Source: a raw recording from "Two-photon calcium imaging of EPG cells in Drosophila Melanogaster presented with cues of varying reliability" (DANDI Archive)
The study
The authors image EPG (head-direction) neurons in head-fixed Drosophila walking on an air-supported ball, with a visual stripe and/or wind as direction cues, to ask how cue reliability shapes the head-direction signal and how cues are combined and learned.

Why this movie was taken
It is one of many recordings under different cue conditions. Adult female fly 20 (60D05/GCaMP7f) sees a bright stripe in closed loop: inverted gain (stripe moves the wrong way when the fly turns) until 19.8 s, ending an 800 s block, then normal gain. GCaMP7f brightens with calcium. The protocerebral bridge runs across the frame; each half maps the full circle of directions. Top: fluorescence, mean of 12 planes. Bottom: rise above each pixel's 20th percentile in this clip, more smoothed; leftover brain movement also shows there. Excerpt, 0 to 59.46 s, 183 frames about 0.33 s apart, each averaging 3 volumes; motion-corrected in plane. Depth is lost; scale unknown; view may be rotated or mirrored. The stripe and fly are not shown. Recorded cumulative heading: 256° at 7.5 s, 142° at 15 s, 278° at 18 s, 49° at 28.5 s, 16 to 91° until 49.5 s, then 40° to -337° by 55.5 s.

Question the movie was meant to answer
Where is EPG activity along the bridge, and does its position, extent or brightness change over time, with turns or across the gain switch?

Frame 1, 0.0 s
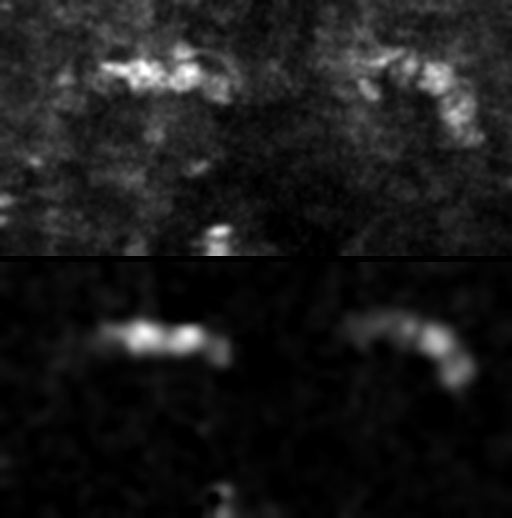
EPG neurons are the fly's compass cells. From other work, each has dendrites in one wedge of the ring-shaped ellipsoid body and sends an axon to one glomerulus of the protocerebral bridge. Local excitation and broad inhibition, partly through Delta7 neurons, hold activity to a single bump on the ring, which appears in the bridge as two copies, one per half. PEN neurons push the bump round when the fly turns, while visual ring neurons anchor it to the stripe through plastic inhibitory synapses. Inverted gain sets these inputs against each other, because the stripe reports the opposite turn from self-motion. The switch at 19.8 s restores agreement, testing which input steers the bump and whether any learned mapping persists.

At this moment, late in the inverted block, the compass holds a well-formed heading signal. GCaMP7f reports raised calcium in a few neighbouring glomeruli of each half: middle to medial ones in one half, lateral ones in the other. This offset fits two copies of one bump, since the map repeats across the bridge rather than mirroring at the midline. One copy is brighter, perhaps from unequal expression or sampling depth. One frame cannot show whether the bump follows stripe or self-motion.

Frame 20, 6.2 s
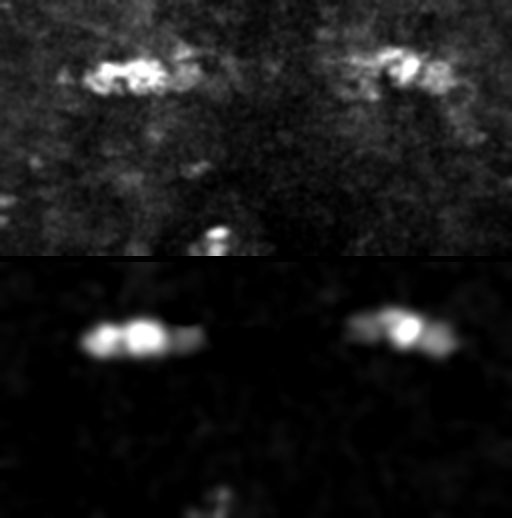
The EPG bump is rotating back and forth. In one half (frame left) activity swings laterally by 1 s, returns medially by 2 to 3.3 s, then moves laterally again from 4.2 to 6.2 s, ending about one glomerulus from its starting place. The other copy moves in step, but medially when the first goes lateral. This coordinated shift strengthens the earlier reading that both copies come from one bump on a repeating map. The glomeruli stay put while neighbouring ones trade calcium, so tissue movement cannot explain it.

One glomerulus is roughly 45° of heading in the known map. Both lateral swings go with rising heading: 0 to 55° by 1.5 s, then 71 to 151° from 4.5 to 6.0 s, during which the bump covers only about 35°. The medial swing of roughly 65° comes with just 9° of recorded fall, so turning alone does not account for it. PEN input and the stripe are both candidate drives.

GCaMP7f signal dips near 2.5 s, while recorded heading hardly changes, then climbs in both halves. In other work the EPG bump grows with turning speed (PMC12724720), so slower turning is a likely reason for the dip, although weaker cue input is also possible.

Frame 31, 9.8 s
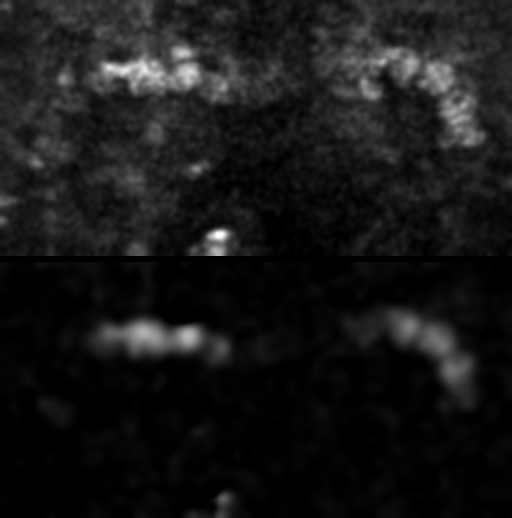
The EPG bump reverses direction, then weakens and spreads. Until 7.5 s it continues its earlier drift, with calcium rising more laterally in one half (frame left) and more medially in the other, both copies bright and compact. Between 7.8 and 8.5 s it swings back: the first copy recruits medial glomeruli while its most lateral one goes dark, and the other copy spreads into the lateral arm of the bridge. The centre moves roughly one to one and a half glomeruli, perhaps 45 to 70°.

Recorded heading falls from 256° at 7.5 s to 142° at 15 s, so the reversal fits a change in turning direction. Timing cannot separate PEN drive from stripe drive, because the inverted stripe reverses whenever the fly does.

By 9.8 s activity is dimmer and spans about three to four glomeruli per half. Slow GCaMP7f decay may leave a trail behind the moving bump, but the newly active glomeruli also stay modest. Slower turning or conflicting inputs could explain this.

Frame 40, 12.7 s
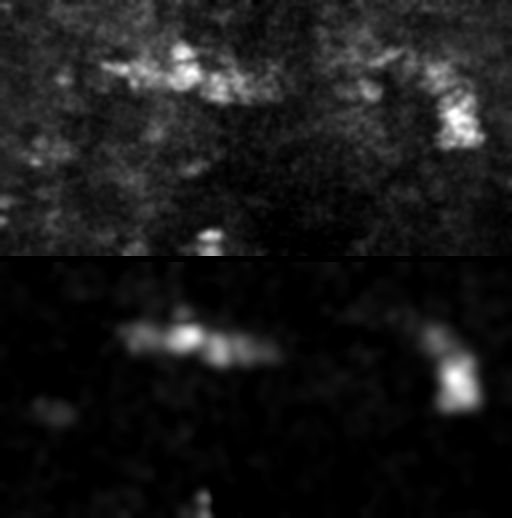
The EPG bump sharpens where it was, then makes a fast step in the direction it took near 8 s. Until 11.1 s both copies stay dim and broad, with only weak calcium in the glomeruli ahead. At 11.8 s activity concentrates and its peak brightens while leaning slightly back. By 12.4 s the peak moves medially in one half (frame left) and into the lateral arm of the other, and by 12.7 s the formerly active glomeruli have faded. That is roughly one and a half glomeruli, about 75°, in 0.6 s.

The earlier broad phase therefore looks like a slow or undecided bump rather than a failing one. The step has the direction linked to falling heading, but recorded heading falls only from 172° at 12.0 s to 157° at 13.5 s, far less than the bump moves. A brief turn between the heading samples could have raised PEN drive; otherwise the bump has jumped ahead of the fly, as could happen when self-motion and the inverted stripe disagree. Faint calcium in the first half's far lateral region may be the map wrapping round.

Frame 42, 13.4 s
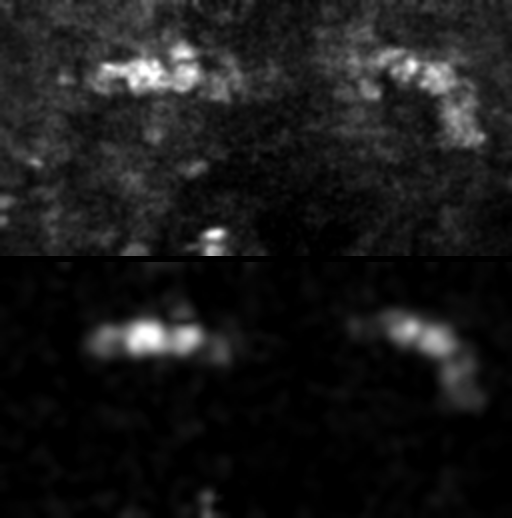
The EPG bump holds for a moment, then jumps back, undoing its last step. At 13.1 s both copies are still in place and slightly dimmer. By 13.4 s calcium peaks about one glomerulus more laterally in one half (frame left), whose medial glomeruli have nearly gone dark, while the other copy leaves the lateral arm for more medial glomeruli. That is roughly 60° within one frame interval. The dim lateral arm is probably GCaMP7f signal still decaying behind the bump.

Faint activity at the first half's far lateral end disappears with its medial tail, which supports the wrap-round reading.

Recorded heading shows no counter-turn to match: it falls slowly from 172° at 12.0 s to 142° at 15.0 s. Step and return together therefore look more like a brief excursion of the bump than a turn and its reversal. Conflicting stripe input pulling the bump back is one possibility, but a turn and counter-turn shorter than the 1.5 s between heading samples is not excluded.

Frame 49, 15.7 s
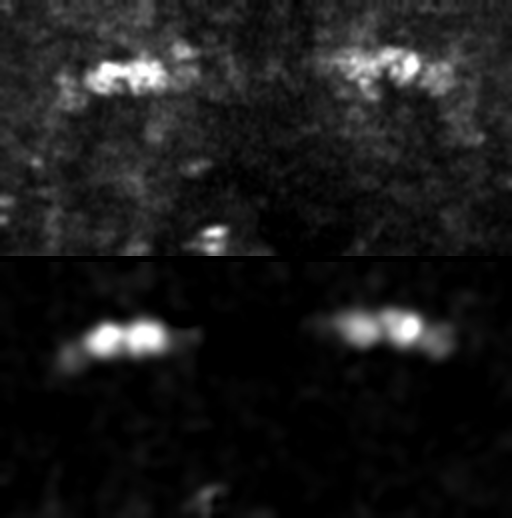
The EPG bump wavers around one position, then rotates in the direction of its last jump, brightening as it goes. Until 15.0 s the peak glomerulus stays the same while its flanks trade calcium: activity leans laterally in one half (frame left) at 13.7 to 14.0 s, then back by 14.4 s, when the other half's lateral arm lights again. That rekindling is renewed firing rather than GCaMP7f decay, although the arm's dimming just after 13.4 s does fit decay.

From 15.0 to 15.7 s the first copy recruits lateral glomeruli as its medial one fades, and the other copy leaves its lateral arm for medial glomeruli, a shift of about one glomerulus (roughly 45°).

Heading stops its net fall and climbs from 142° at 15 s to 278° at 18 s, so this is probably a new turn the opposite way. Falling heading near 8 s went with the opposite bump movement, suggesting a consistent sign. PEN drive would explain both, but a bump following the inverted stripe would also reverse.

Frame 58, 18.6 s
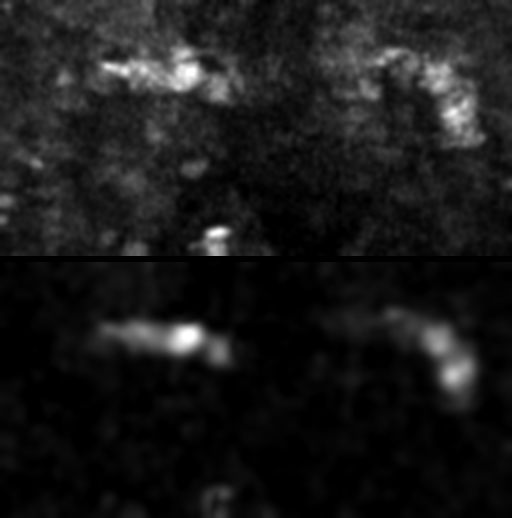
The EPG bump holds nearly still, edges on, then sweeps back quickly. Until 17.0 s calcium stays in the same two main glomeruli of each half, with only small flank changes. By 17.6 s it leans laterally in one half (frame left) and medially in the other. By 18.6 s it has reversed past its earlier position: the first copy peaks about two glomeruli more medially, and the other has run down the lateral arm, roughly 85° in a second. The dim tail behind each copy is probably GCaMP7f decay.

Heading rises from 142° at 15.0 s through 225° at 16.5 s to 278° at 18.0 s, yet the bump moved only about one glomerulus in that time and was already turning back by 18.0 s. The inverted stripe may be opposing PEN drive and holding the bump back. The sweep has the direction seen near 8 s with falling heading, and recorded heading does fall by almost 100° between 18.0 and 19.5 s, so a new turn probably drives it. It precedes the gain switch, which therefore cannot be its cause.

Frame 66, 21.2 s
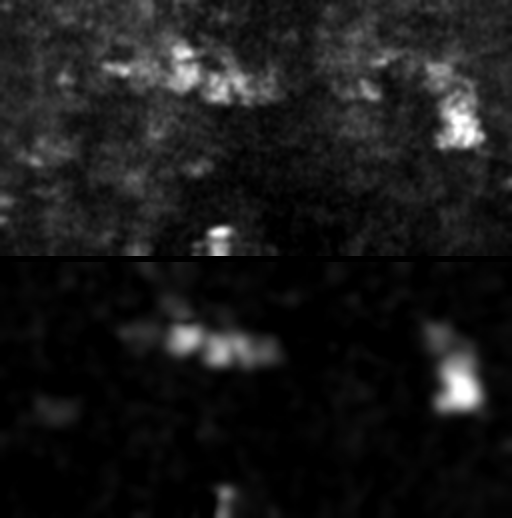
The EPG bump crosses the gain switch without an immediate jump, then makes a fast step about a second later. From 18.9 to 19.9 s both copies hold the same glomeruli and dim slightly. At 20.3 s calcium leans back, laterally in one half (frame left) and medially in the other, but no more than in earlier wavering. By 20.9 s the first copy has recruited more medial glomeruli and the other has run to the end of the lateral arm, roughly 45 to 90°, and both hold there at 21.2 s.

A steady bump at the switch makes sense, because new gain matters only when the fly turns. The step has the direction linked to falling heading, and heading falls overall from 278° at 18 s to 49° at 28.5 s. PEN and stripe input should now agree, but earlier steps were as fast, so this is not evidence of better tracking. One copy brightens strongly while the other broadens. Faint calcium returns to the first half's far lateral end, again fitting wrap-round.

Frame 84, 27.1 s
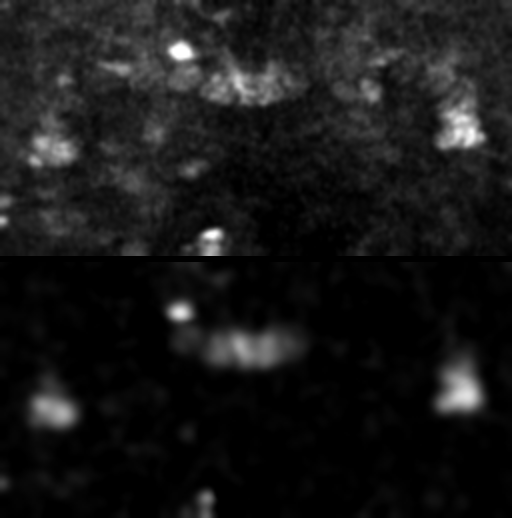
The EPG bump rocks about one glomerulus around its new position and ends slightly further on. In one half (frame left), calcium shifts medially by 22.2 s, leans back laterally at 23.2 s and more clearly at 25.2 s, then moves medially again by 27.1 s. The far lateral glomerulus of that half brightens when the bump is medial, nearly vanishes at 25.2 s and is strongest at 27.1 s. This alternation makes wrap-round, guessed earlier, convincing: the bump spans the seam where the circular map is cut. By 27.1 s the central patch lies across the midline, so each copy lights both the medial and the lateral end of its own half.

The rocking follows the fly's turns. Heading falls from 153° at 21.0 s to 95° at 22.5 s, returns to about 120° by 24.0 to 25.5 s, then falls to 71° at 27.0 s, and the bump goes forward, back and forward by 40 to 50° each. Falling heading moved the bump forward before the switch too, when the stripe moved the other way, so self-motion, probably through PEN neurons, sets the direction.

A compact spot beside the bridge brightens soon after the bump reaches the seam and stays bright while it remains there. It may be a cell body or neurite and should not be counted as bump.

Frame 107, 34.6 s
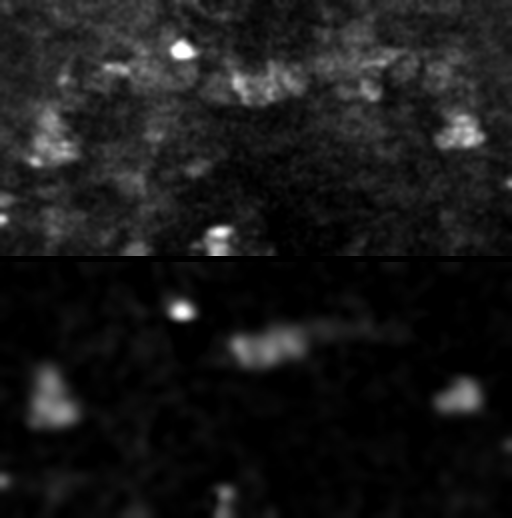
The EPG bump keeps rocking across the seam of the circular map, with a net advance of nearly one glomerulus. It edges forward to 27.8 s, then leans back by 29.7 s: trailing glomeruli light in one half (frame left) while that half's far lateral end nearly goes dark, and the other copy spreads back up its arm. It returns by 30.7 s, wavers and is further forward at 32.7 s, leans back weakly at 33.3 s, then moves furthest forward at 34.6 s. Calcium now climbs the first half's lateral arm, the other half's lateral end shrinks, and a faint trace enters that half's more lateral medial-group glomeruli.

The main swings match the turns: heading falls to 49° at 28.5 s, rises to 91° at 30.0 s, then falls through 47° at 33.0 s to 30° at 34.5 s, while the bump goes back by about 55° and forward by about 65 to 70°. This is close tracking, in both sign and size, with PEN and stripe input in agreement. The smaller wavering within a second or so is finer than the heading samples, so small turns are only a probable cause of that.

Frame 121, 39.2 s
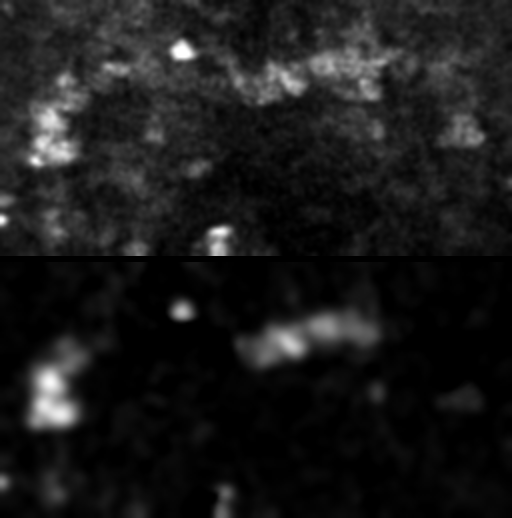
The EPG bump backs up across the seam of the map, then makes its largest forward move since the seconds just after the gain switch. From 35.3 to 36.9 s, calcium falls at the lateral end of one half (frame left), a weak glomerulus lights at the trailing edge of that half's medial group, and the other half's lateral arm brightens. By 37.6 s this reverses. At 39.2 s the first half's lateral arm is bright over two to three glomeruli, the other half's medial glomeruli are active and its lateral end is almost dark. This exchange confirms that both copies wrap.

Heading rises from 30° at 34.5 s to 64° at 36.0 s as the bump backs up, then falls to 16° by 39.0 s as it advances, so both moves have the expected sign. The forward move is about two glomeruli, roughly 90°, against less than 50° of recorded turning, so the bump runs ahead of the fly unless a faster turn fell between samples. Faster turning would also explain the brightening.

The spot beside the bridge starts to dim at 39.2 s, as the bump leaves the seam; it may belong to an EPG neuron tuned there.

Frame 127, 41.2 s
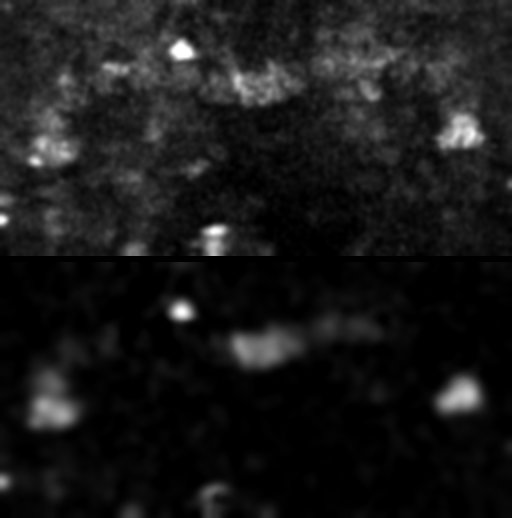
The EPG bump holds briefly at its forward position, then backs across the seam of the map more slowly than in its earlier jumps. At 39.5 s activity still reaches up the lateral arm of one half (frame left) and along the other half's medial glomeruli. From 39.9 s these leading glomeruli fade, while the other half's lateral end begins to light; it is strongest at 41.2 s. The midline patch also shifts toward the first half, so both copies retreat together by roughly one glomerulus, about 45°, over about 1.5 s.

GCaMP7f decay could explain the lingering glimmer in the leading glomeruli, but the lateral end's rise needs new firing. Heading rises from 16° at 39.0 s to 40° at 40.5 s and 64° at 42.0 s, so a slow turn probably drives the retreat. The retreat also takes back part of the bump's lead over the fly from the last forward move.

The spot beside the bridge is dimmest at 39.9 to 40.2 s, about half a second after the bump was furthest from the seam, and recovers as the bump returns. A short lag of this kind fits calcium in a cell body or neurite tuned near the seam.

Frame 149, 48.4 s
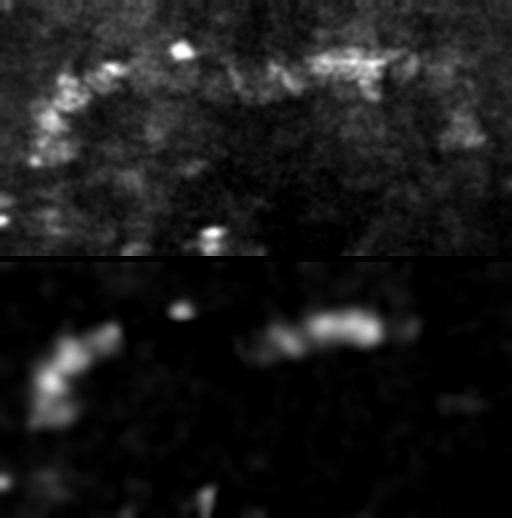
The EPG bump makes a full back-and-forth swing across the seam of the map, then a strong forward sweep. It edges forward by 42.5 s, then retreats: by 44.8 s calcium has nearly left the lateral end of one half (frame left), weak trailing glomeruli light in that half's medial group, and the other half's lateral end is brightest. By 46.1 s it has returned forward, and it roughly holds to 47.4 s. By 48.4 s the first half's lateral arm is active over three to four glomeruli, the other half's medial group is bright and its lateral end is nearly dark.

The retreat goes with heading rising from 64° at 42.0 s to 88° at 43.5 s. The forward moves have the direction linked to falling heading, but they are too large for the recorded turn: from 44.8 s the bump covers about three glomeruli, roughly 135°, while heading falls only from 72° at 45.0 s to 34° at 48.0 s. A fixed offset between compass and heading therefore does not survive this sweep, even though stripe and self-motion agree. Brief turns between samples, or PEN drive overshooting the fly's turn, could explain it. It precedes the large recorded fall after 49.5 s, so it is not that turn.

The spot beside the bridge dims by 47.0 s, before the last sweep, so over a second or so it follows the bump only loosely.

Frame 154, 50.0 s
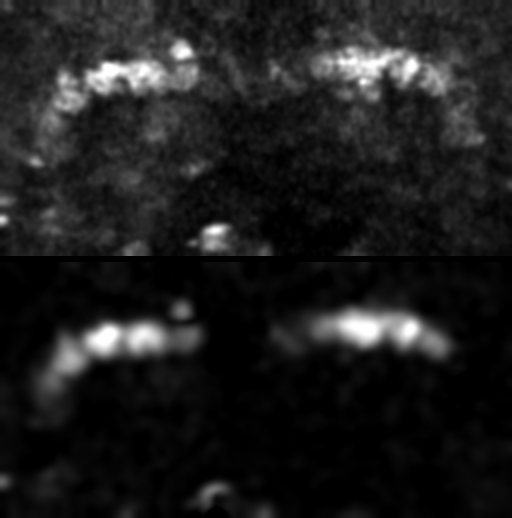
The EPG bump drifts slowly forward while broadening, then leaps ahead in a single frame interval as the fly's largest recorded turn begins. From 48.4 to 49.7 s calcium creeps up the lateral arm of one half (frame left) and laterally in the other half, but the trailing glomeruli stay active and the first copy spreads over about five glomeruli. That copy's peak is lower, yet calcium summed over the bridge rises slightly, so more EPG neurons share the activity rather than fewer. By 50.0 s it peaks in the next, more medial glomeruli and its lateral end has faded, while the other copy reaches the start of its lateral arm. The last step is roughly one glomerulus, about 40°.

Heading hardly changes from 48.0 s (34°) to 49.5 s (40°), so turning does not account for the slow drift. It then falls to -127° by 51.0 s, and the leap has both the timing and the direction expected of that turn. Both copies also brighten sharply, as expected if fast turning increases PEN drive. The stripe now agrees with self-motion, so it may contribute too. The fading far lateral end is probably GCaMP7f decay.

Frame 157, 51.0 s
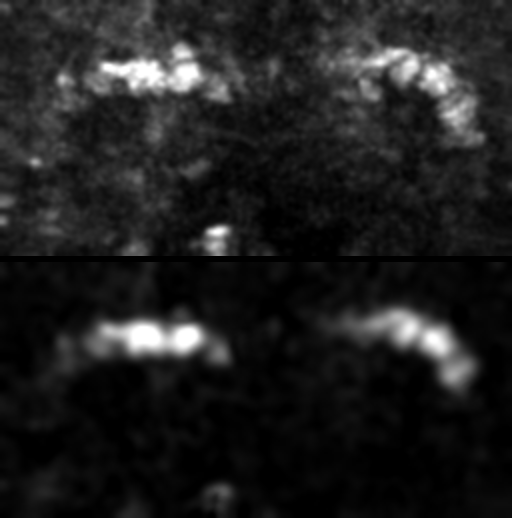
The EPG bump holds in place for a frame while brightening, then goes on rotating in its forward direction. At 50.3 s its centre has not moved, but calcium rises in both trailing and leading glomeruli of each copy. Decay alone cannot raise signal, so the neurons just behind the peak are still firing and the whole bump has grown.

By 51.0 s the first copy (frame left) peaks about one glomerulus more medially and begins to light the next, its lateral arm is nearly dark, and the other copy runs well down its own lateral arm. That is roughly 60° in about 0.7 s, so the bump is approaching the seam from its other side. Calcium summed over the bridge peaks near 50.6 s, the highest of the movie so far.

Heading falls 167° between 49.5 and 51.0 s, about 110° per second. Since 49.7 s the bump has moved about 100°, so it rotates fast but trails the fly. Sustained PEN drive, with the stripe agreeing, probably carries it; its strength would fit the brightening. The hesitation may be an uneven turn or competition between old and new bump positions.

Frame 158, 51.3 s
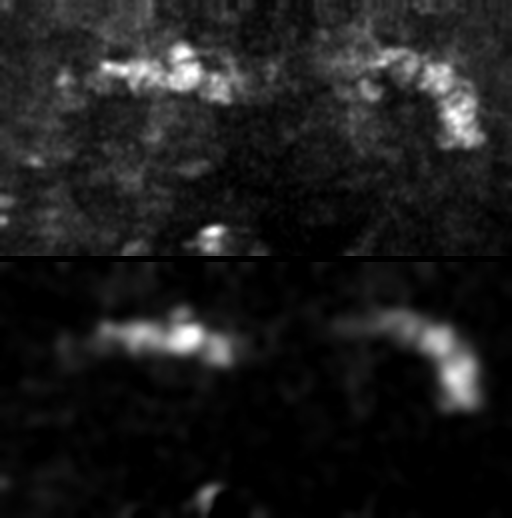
The EPG bump keeps rotating forward without another check and has now reached the end of the map, though it has not yet wrapped. In one half (frame left) the trailing glomerulus loses much of its calcium, the next one holds the peak and the more medial one brightens. In the other half, activity drains from the top of the arch and fills the lateral arm to its tip. Both copies move together by nearly one glomerulus, about 35° in 0.33 s, which is at or above the fly's average of 83° per second recorded from 51.0 to 52.5 s.

The rise ahead requires newly firing EPG neurons, probably driven by PEN input with the stripe agreeing. The dimming behind probably combines Delta7-linked inhibition with GCaMP7f decay, which would leave the visible tail. The first half's far lateral end stays nearly dark, so the seam crossing has not begun.

The spot beside the bridge starts to brighten again as the bump nears the seam, as it did when the bump first reached the seam after the gain switch.

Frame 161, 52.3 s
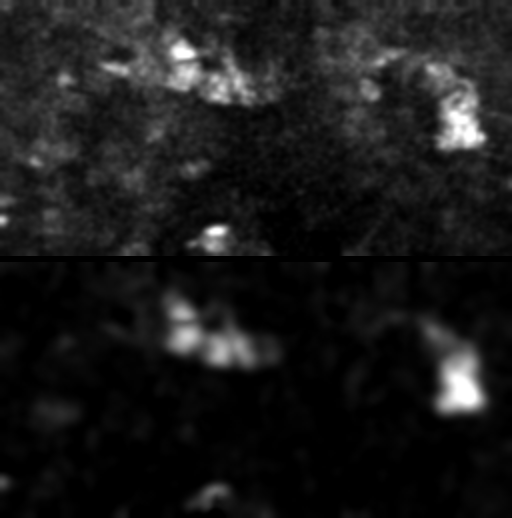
The EPG bump first sheds its trailing edge, then moves forward again and begins to cross the seam. From 51.3 to 51.9 s the peak glomerulus in one half (frame left) does not change, but those lateral to it lose most of their calcium, while the other copy abandons the arch and gathers in its lateral arm. By 52.3 s the first copy has shared its activity with more medial glomeruli, a faint glow reaches the next, and the other copy is brightest at the arm's tip.

The net advance is about one glomerulus, perhaps 45° in a second, while heading falls 125° from 51.0 to 52.5 s, about 83° per second. The compass is therefore lagging the turn. Part of the lag may be slow GCaMP7f, but the unmoved peak suggests that the bump itself hesitates. Trailing neurons going quiet, with indicator decay, would explain the narrowing; PEN drive, with the stripe agreeing, probably supplies the late step.

A faint patch appears at the first half's far lateral end, so wrapping may be starting, although the other half's medial glomeruli remain nearly dark.

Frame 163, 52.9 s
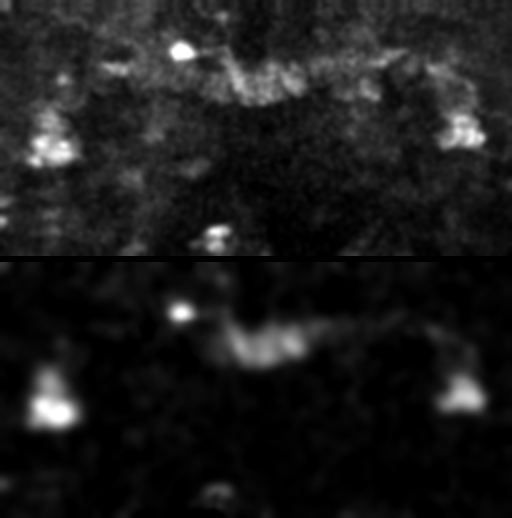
The EPG bump crosses the seam of the map in about 0.6 s, with both copies wrapping together. By 52.6 s the far lateral tip of one half (frame left) lights clearly, while that half's trailing glomerulus fades. By 52.9 s the lateral tip is bright and activity is climbing its arm, the midline patch reaches into the other half's medial glomeruli, and the other half's lateral arm is active only at its tip. The faint patch at 52.3 s was therefore the start of wrapping.

The advance is roughly one and a half glomeruli, about 75°, faster than the fly turned at any recorded stage of this turn. Most of the heading fall had already been recorded by 52.5 s (-252°), and little follows by 54.0 s (-265°). The bump is thus catching up with a turn it had trailed, probably through stored PEN drive or the stripe, now in agreement, drawing it to the new heading. Strong new calcium ahead means newly recruited neurons; the leftover behind may be GCaMP7f decay.

The spot beside the bridge brightens as the adjacent glomerulus darkens, and a thin process links it to the bridge near the midline. It is probably the cell body of an EPG neuron tuned near the seam.

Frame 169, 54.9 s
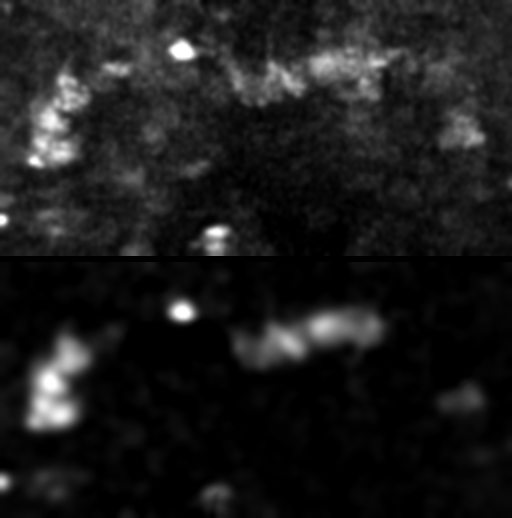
The EPG bump stalls just past the seam, backs up slightly, then leaps forward. At 53.3 s it still advances, with calcium climbing the lateral arm of one half (frame left) and entering the other half's medial glomeruli. From 53.9 to 54.6 s these leading glomeruli fade while the other half's lateral tip brightens again, which needs renewed firing. By 54.9 s the first copy fills its arm over three to four glomeruli, the other half's medial group is bright, and the midline patch and lateral tip have dimmed: roughly 45° in one frame interval.

The stall fits a pause in the turn, since heading falls only 13° from 52.5 to 54.0 s, and the leap fits its resumption, with a further 72° of fall by 55.5 s. The bump has now circled the map to about where it was at 48.0 s, while heading has fallen by a similar amount, close to one turn. This is strong evidence for near one-to-one tracking of a whole turn, probably through PEN and stripe input in agreement.

The spot beside the bridge dims as the bump passes beyond the seam at 53.3 to 53.6 s and recovers as it slips back, with a short delay. That supports a cell body tuned near the seam.

